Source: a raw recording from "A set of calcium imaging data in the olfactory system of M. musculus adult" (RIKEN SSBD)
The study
In vivo two-photon GCaMP imaging at several levels of the adult mouse olfactory system (sensory neuron cell bodies, their axon terminals in glomeruli, mitral/tufted cells), comparing activity during nasal airflow and during odors at several dilutions.

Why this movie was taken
It is one recording of many in an odor and dilution series, not chosen for what it shows. A tracheotomized mouse expresses GCaMP3 in mitral/tufted cells of the olfactory bulb (dendrites in glomeruli, inferred). Odor: benzaldehyde 1:100 (inferred from the label) for 12 s. Stimulus times are not recorded; onset near 55 s is inferred from other trials, so offset would be near 67 s. Artificial sniffing, one cycle per 0.6 s (inferred). Both panels show the same 509 x 24 µm strip. Top: fluorescence, gray. Bottom: dF/F against the mean of 48-53 s, blurred 4 µm: black no change, red to yellow to white increase, blue to cyan decrease. 264 frames, 0.106 s apart, each the mean of 3 scans, covering 48.0-75.9 s of an 81 s recording. No motion or bleaching correction; detector offset not subtracted.

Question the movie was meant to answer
Does fluorescence change along the strip around the odor exposure, and if so where, when and in which direction?

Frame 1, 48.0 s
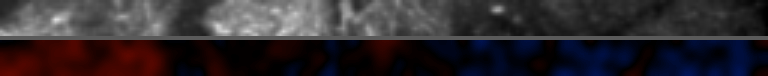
The mitral and tufted cells of this mouse's olfactory bulb are at rest before odor, apart from mild ongoing fluctuations. The strip probably crosses several glomeruli, seen as bright, textured patches of neuropil separated by darker gaps. In each glomerulus, axons of sensory neurons sharing one odorant receptor release glutamate onto mitral/tufted dendritic tufts. Depolarization and spikes admit calcium, which brightens GCaMP3, while periglomerular, short-axon and granule cells provide inhibition that can push activity below baseline. Resting brightness also depends on how much GCaMP3 and dendrite each patch holds, so the brightest glomerulus is not necessarily the most active.

Because the mouse breathes through its trachea, artificial sniffing sets nasal airflow, which can itself drive sensory neurons. Benzaldehyde, expected near 55 s, will test which glomeruli are excited, suppressed or unaffected relative to that airflow-driven background.

At 48.0 s, the glomerular neuropil at one end of the strip sits slightly above its own pre-odor mean, the brightest glomerulus lies close to its mean, and much of the dim opposite half is slightly below. This could reflect spontaneous or sniff-coupled activity, but a small focus shift or, in the dim tissue, noise could do the same; one frame cannot decide.

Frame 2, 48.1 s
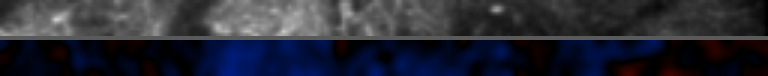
The mitral and tufted cells show no odor response here; the small pre-odor deviations reshuffle within about 0.1 s. The neuropil at the end that was above its mean falls back close to it, the brightest glomerulus and its dimmer neighbour dip about 8% and 4% below theirs, and parts of the dim far end move from below to slightly above.

This speed does not rule out calcium. At body temperature GCaMP3's own decay half-time is near 0.13 s, inferred from its comparison with a faster variant (PMC4630588), so a dip of this size within 0.1 s is possible when dendritic calcium declines between bursts of input. The dendritic texture of the brightest glomerulus dims in place, while the thin bright process beside it stays within about 1% of its brightness, which fits falling activity in that tuft better than tissue moving through focus. Spontaneous or sniff-coupled activity is therefore the likelier source, with noise adding to it in the dim tissue, although two frames cannot show a rhythm. Fluctuations of this size are the background an odor response must exceed.

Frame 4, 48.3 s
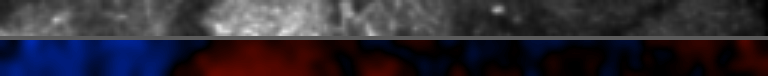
The mitral/tufted dendrites of the brightest glomerulus are probably starting a small, airflow-driven calcium rise. Still about 10% below their pre-odor mean at 48.2 s, they move about 8% above it by 48.3 s across almost the whole tuft, and part of the neighbouring glomerulus follows more weakly. Meanwhile the neuropil at the near end sinks about 10% below its mean by 48.2 s and stays there.

Synchronous sensory input shared by a glomerulus would lift its dendrites together, so sniff coupling is plausible. The opposite signs argue against a uniform brightness change. Tissue tilting through focus could also give opposite signs, but the near-end dendrites dim in place without blurring or sideways shift, so they more likely occupy a different phase of the same rhythm. Recurrence about every 0.6 s in step with the artificial sniff would support this. Odor is not expected yet.

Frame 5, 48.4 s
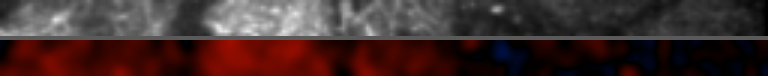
The mitral/tufted dendrites of several glomeruli are now brightening together, consistent with a shared burst of airflow-driven input. The brightest glomerulus continues the rise seen at 48.3 s, to about 15% above its mean, its neighbour strengthens, and the neuropil at the near end swings from about 10% below to 9% above its pre-odor mean. The gaps between these patches stay closer to their means, and the dim far half shows only scattered, weak deviations of both signs. Different receptors' glomeruli could rise together because one sniff reaches many sensory neurons at once, each following its own airflow sensitivity.

Continued growth over successive frames in the brightest glomerulus strengthens the calcium reading. The near end begins its rise about one frame later. Its fine structure stands out more now, but only in proportion to its overall brightness and in the same places, as expected when its dendrites brighten rather than when tissue returns into focus. A delay of this kind suggests that each glomerulus has its own phase in the sniff. Benzaldehyde is still not expected.

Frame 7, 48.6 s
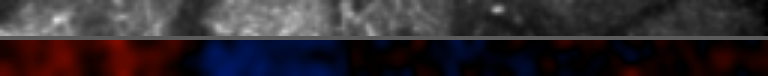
The mitral/tufted dendrites of the brightest glomerulus do not hold the brightening seen at 48.4 s. Their signal drops almost to its pre-odor mean by 48.5 s and is about 6% below it by 48.6 s. Such a quick fall fits a brief burst of input that ends within one sniff, given GCaMP3's decay half-time of roughly 0.1 s at body temperature (inferred from PMC4630588). The dip is poor evidence for suppression, because a rhythmic signal must fall below a mean that includes its own peaks. The tuft's pattern dims in place, without a shift.

The neighbouring glomerulus also returns near its mean, while the near-end neuropil peaks later, at 48.5 s about 16% above its mean, and remains above as it declines. This lag of about 0.1 s suggests staggered glomerular input, set by sensory timing or by local inhibition.

The brightest glomerulus dipped similarly at 48.1-48.2 s, hinting at a roughly half-second rhythm. That is close to the inferred artificial sniff. Breathing could also move the bulb rhythmically, but the dark gap and thin process between the glomeruli change much less than the tufts do.

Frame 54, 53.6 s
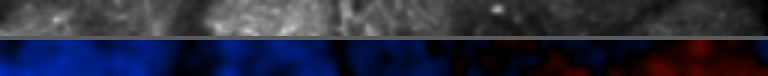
Airflow-driven mitral/tufted activity explains the pre-odor fluctuations best, with no lasting change in the tissue since 48.6 s. The rhythm repeats in every cycle with a period of 0.60 s, matching the inferred artificial sniff. In the latest cycle, dendrites of the brightest glomerulus rise within about 0.2 s to a peak at 53.2 s, then fall over the next three frames. The near-end neuropil bottoms at 53.1 s and peaks at 53.3 s, the same order and lag as at 48.4-48.5 s, and swings by a similar 13-15% either side of its mean. The dim far-end patch tends weakly, by about 2%, the opposite way.

These changes follow glomerular borders while the dark gaps stay near their mean, suggesting that each glomerulus has its own sniff phase, probably set by its sensory input and local inhibition. In other work, airflow drives sensory axons in about half of glomeruli, with receptor-specific strength (PMC13116878). Movement is an unlikely cause: the tissue does not shift with the rhythm, and the thin process between glomeruli varies by only about 1%. Benzaldehyde is not yet expected.

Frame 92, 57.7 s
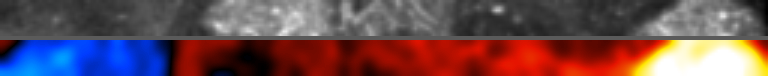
Benzaldehyde reaches the sensory neurons at about 55.1 s and at first excites the whole strip; only then do the glomeruli split into excited and suppressed groups. The dim far-end tuft leads, brightening by about 60% within one frame. Over the next 0.1-0.4 s the near-end neuropil (about +50%), a weakly labelled glomerulus beside the far-end tuft (about +60%), the brightest glomerulus (about +60%) and its neighbour (more than doubled) follow. The far-end tuft is stronger on the second sniff and stays at least about 80% up between its peaks, so its receptor probably binds benzaldehyde well. The neighbour peaks again near 56.1 s, then weakens with each sniff, to about +57% at 57.3 s, probably through adaptation or inhibition. The brightest glomerulus peaks at about +43% at 57.3 s, as the far-end tuft dips, and returns close to baseline between peaks. The weakly labelled glomerulus fades within about a second to a faint haze, part of which may be light scattered from the far-end tuft.

Near-end excitation lasts only about 0.7 s. Its signal crosses below baseline at 55.8 s and reaches about -26% by 57.7 s, with little rhythm left. Excitation turning into suppression suggests that benzaldehyde drives its sensory neurons and then adapts or blocks them, or recruits strong periglomerular and short-axon inhibition. In awake mice, many mitral/tufted glomeruli respond less as odor concentration rises further, which a model explains by inhibition (PMC11908152). Movement is an unlikely cause, because nearby inactive structures stay in place and do not dim.

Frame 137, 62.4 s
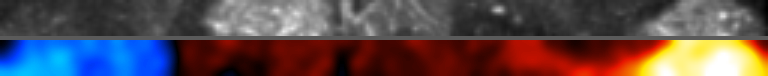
The benzaldehyde response is sustained, with excitation easing and suppression holding while odor is presumably still present. The far-end glomerulus remains strongly excited through every sniff cycle but sits somewhat lower than at 57.7 s at a comparable phase. Sensory-neuron adaptation or presynaptic inhibition of their terminals probably trims its input; uncorrected bleaching could contribute. It is still lowest, near 62.2 s, when the brightest glomerulus peaks, so odor-driven input appears to keep its own sniff phase.

The glomerulus next to the brightest loses more than half of its sustained elevation: its dendrites return almost to baseline at 61.9-62.0 s, then rise with the brightest. Both nevertheless keep an odor-driven component, carried mainly in the sniff rhythm. They peak at about +38% and +29%, against +10 to 20% before odor, and average about 16-18% above baseline. Benzaldehyde probably adds to the airflow drive of their sensory neurons at one phase of each sniff.

Near-end neuropil deepens to about -32% by 60 s, then holds near -33%, almost flat across the cycle. GCaMP3's own decay should have finished long before this, so persistent inhibition or reduced sensory drive is likely. Its faint remaining dendritic pattern stays in place, so loss of focus is a poor explanation.

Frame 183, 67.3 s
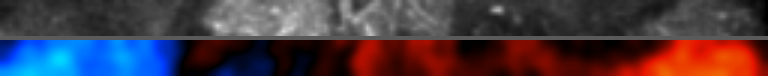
Benzaldehyde drive to the far-end glomerulus is probably being withdrawn, at about the inferred 67 s offset. Its mitral/tufted tuft held near its 62.4 s level until 66.7 s, so little further adaptation accumulated. It then dims over about 0.6 s, still above baseline at 67.3 s. Earlier it recovered after the brightest glomerulus's peak; now it stays low and ends well below its level one sniff before. Loss of sensory input followed by calcium clearance and GCaMP3's slow decay fits this course, and no matching loss of focus is evident. The faint elevation beside the tuft fades too, consistent with scattered light or out-of-focus dendrites.

The brightest glomerulus keeps its sniff rhythm, peaking at 67.0 s and returning near baseline by 67.3 s. Its neighbour, in step with it during the odor, now peaks about 0.1 s later and decays more slowly. The timing of its input or inhibition therefore probably changes as odor leaves.

Near-end neuropil remains suppressed and flat at about -33 to -35%, as it has since 62.4 s. One cycle is too short to tell lingering inhibition from delayed recovery of airflow-driven input.

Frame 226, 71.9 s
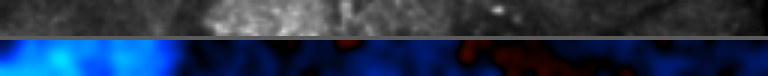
The odor-driven excitation is over, but the bulb has not returned to its pre-odor state. The far-end glomerulus's mitral/tufted tuft falls in steps, with shrinking sniff-locked bumps at 67.9, 68.5 and 69.1 s, and reaches baseline by about 69.5-70 s. Residual benzaldehyde leaving the mucus over a few sniffs would explain this.

Both central glomeruli drop below baseline from about 67.8 s. They are deepest near 69 s, averaging -18% in the brightest and -15% in its neighbour, and have recovered to about -10% by 71.9 s. The brightest keeps its rhythm around this lower level, reaching baseline only at its later peaks near 71.2 and 71.8 s; its neighbour is almost unmodulated. Adapted sensory neurons responding less to airflow, or lingering periglomerular and short-axon inhibition, could produce this undershoot. In other work, glomerular habituation after 30 s of odor was mainly peripheral and took minutes to recover (PMC4585128).

Near-end neuropil deepens slightly to about -39% near 69 s and is still at about -37% at 71.9 s, so its suppression does not require odor to be present. The neighbour's dendrites look less distinct because they dim, with their pattern unmoved, so focal drift is an unlikely cause. The near-baseline far end and dim tissue argue against a uniform loss of signal, although unsubtracted detector offset mutes changes in dim regions.

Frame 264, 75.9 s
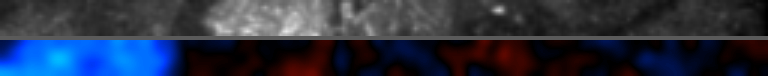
The sniff rhythm is recovering in the two central glomeruli, while near-end suppression outlasts the inferred odor offset by about 9 s. The brightest glomerulus's mitral/tufted dendrites have again risen slightly above baseline at their peaks since about 72.4 s, including 75.4 and 75.9 s, with a clear trough at 75.7 s. Their swing is back near its pre-odor size, around a mean still about 9% low. Its neighbour, almost unmodulated and below baseline around 71.9 s, swings again and peaks slightly later, by up to 0.1 s. Sensory neurons recovering from adaptation, or waning inhibition, could restore these airflow responses. This reversal argues against bleaching as the main cause of their earlier undershoot. The neighbour's dendrites look more distinct because they brighten in place.

Near-end neuropil has begun a slow recovery, from about -37% at 71.9 s to -32%, and a faint sniff ripple of 1-2% reappears with its pre-odor lag of about 0.1 s. Both signs point to returning sensory drive or waning inhibition and weaken bleaching or drift as an explanation. The far-end glomerulus stays near baseline, so benzaldehyde's excitation ended well before its suppression.

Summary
Each olfactory bulb glomerulus pools sensory axons sharing one receptor onto mitral/tufted dendrites, whose calcium GCaMP3 reports. Local inhibition can push activity below its airflow-driven background. Before odor, the central and near-end glomeruli fluctuated with the 0.60 s sniff, at slightly different phases, while the far-end glomerulus moved only about 2%. The tissue did not shift with this rhythm, so it is most likely calcium.

At about 55.1 s benzaldehyde excited the whole strip, the far-end tuft first and the others over the next 0.1-0.4 s. Responses then diverged. The far-end tuft stayed strongly excited, with sniff-locked ripple, until about 67.0 s and reached baseline by about 69.5-70 s. The brightest glomerulus's neighbour more than doubled for two sniffs and then weakened; it and the brightest kept enlarged sniff swings until offset. A weakly labelled glomerulus beside the far-end tuft flashed for less than a second. Near-end neuropil rose about 50%, crossed below baseline at 55.8 s and settled near -33%, almost rhythmless. After offset both central glomeruli undershot, deepest near 69 s, and partly recovered. The near end reached about -39% near 69 s and had begun recovering, to about -32%, by 75.9 s.

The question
This movie answers the question clearly for where, when and in which direction, and only partly for cause. Fluorescence rises everywhere at about 55.1 s. The rise is sustained to 67.0 s in the far-end glomerulus, is strong but quickly declining in the brightest glomerulus's neighbour, and is moderate and sniff-locked in the brightest. Near-end neuropil rises for about 0.7 s, then decreases and does not fully recover by 75.9 s. Three other benzaldehyde recordings of this field show the same sequence. Near-end fluorescence is high again before odor in each, and its faint pattern stays in place while nearby inactive structures do not dim, so odor, not bleaching or drift, is the likely cause. Stimulus times are inferred, and no odorless trial was examined.

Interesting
1. Near-end excitation turns into suppression within a second, abolishes the sniff rhythm and outlasts far-end excitation by at least 6 s. This could mean sensory neurons that benzaldehyde first drives and then adapts or blocks, or persistent local inhibition. I am confident of the sequence, but not of the mechanism. Imaging sensory terminals alongside a calcium-insensitive reference dye, at several dilutions and with GABA receptor blockers, would separate these.

2. Glomeruli hold different sniff phases, and odor changes some of them: the far-end tuft is lowest when the brightest glomerulus peaks, and the latter's neighbour lags it by about 0.05 s before and after odor but moves in step with it during odor. This could carry odor information in timing. Confidence is fairly high for the far-end phase and moderate for the neighbour's small shift, which is shorter than one frame; changing sniff rate and imaging faster would test it.

3. The far-end tuft's first odor cycle (55.1-55.7 s) is weaker than the next, and its decay carries shrinking bumps about 0.6 s apart until about 69.1 s. Odor may build up in and wash out of the mucus over several sniffs. Confidence is high for the bumps and low to moderate for the cause; stopping airflow at offset, with a photoionization detector monitoring odor, would test it.

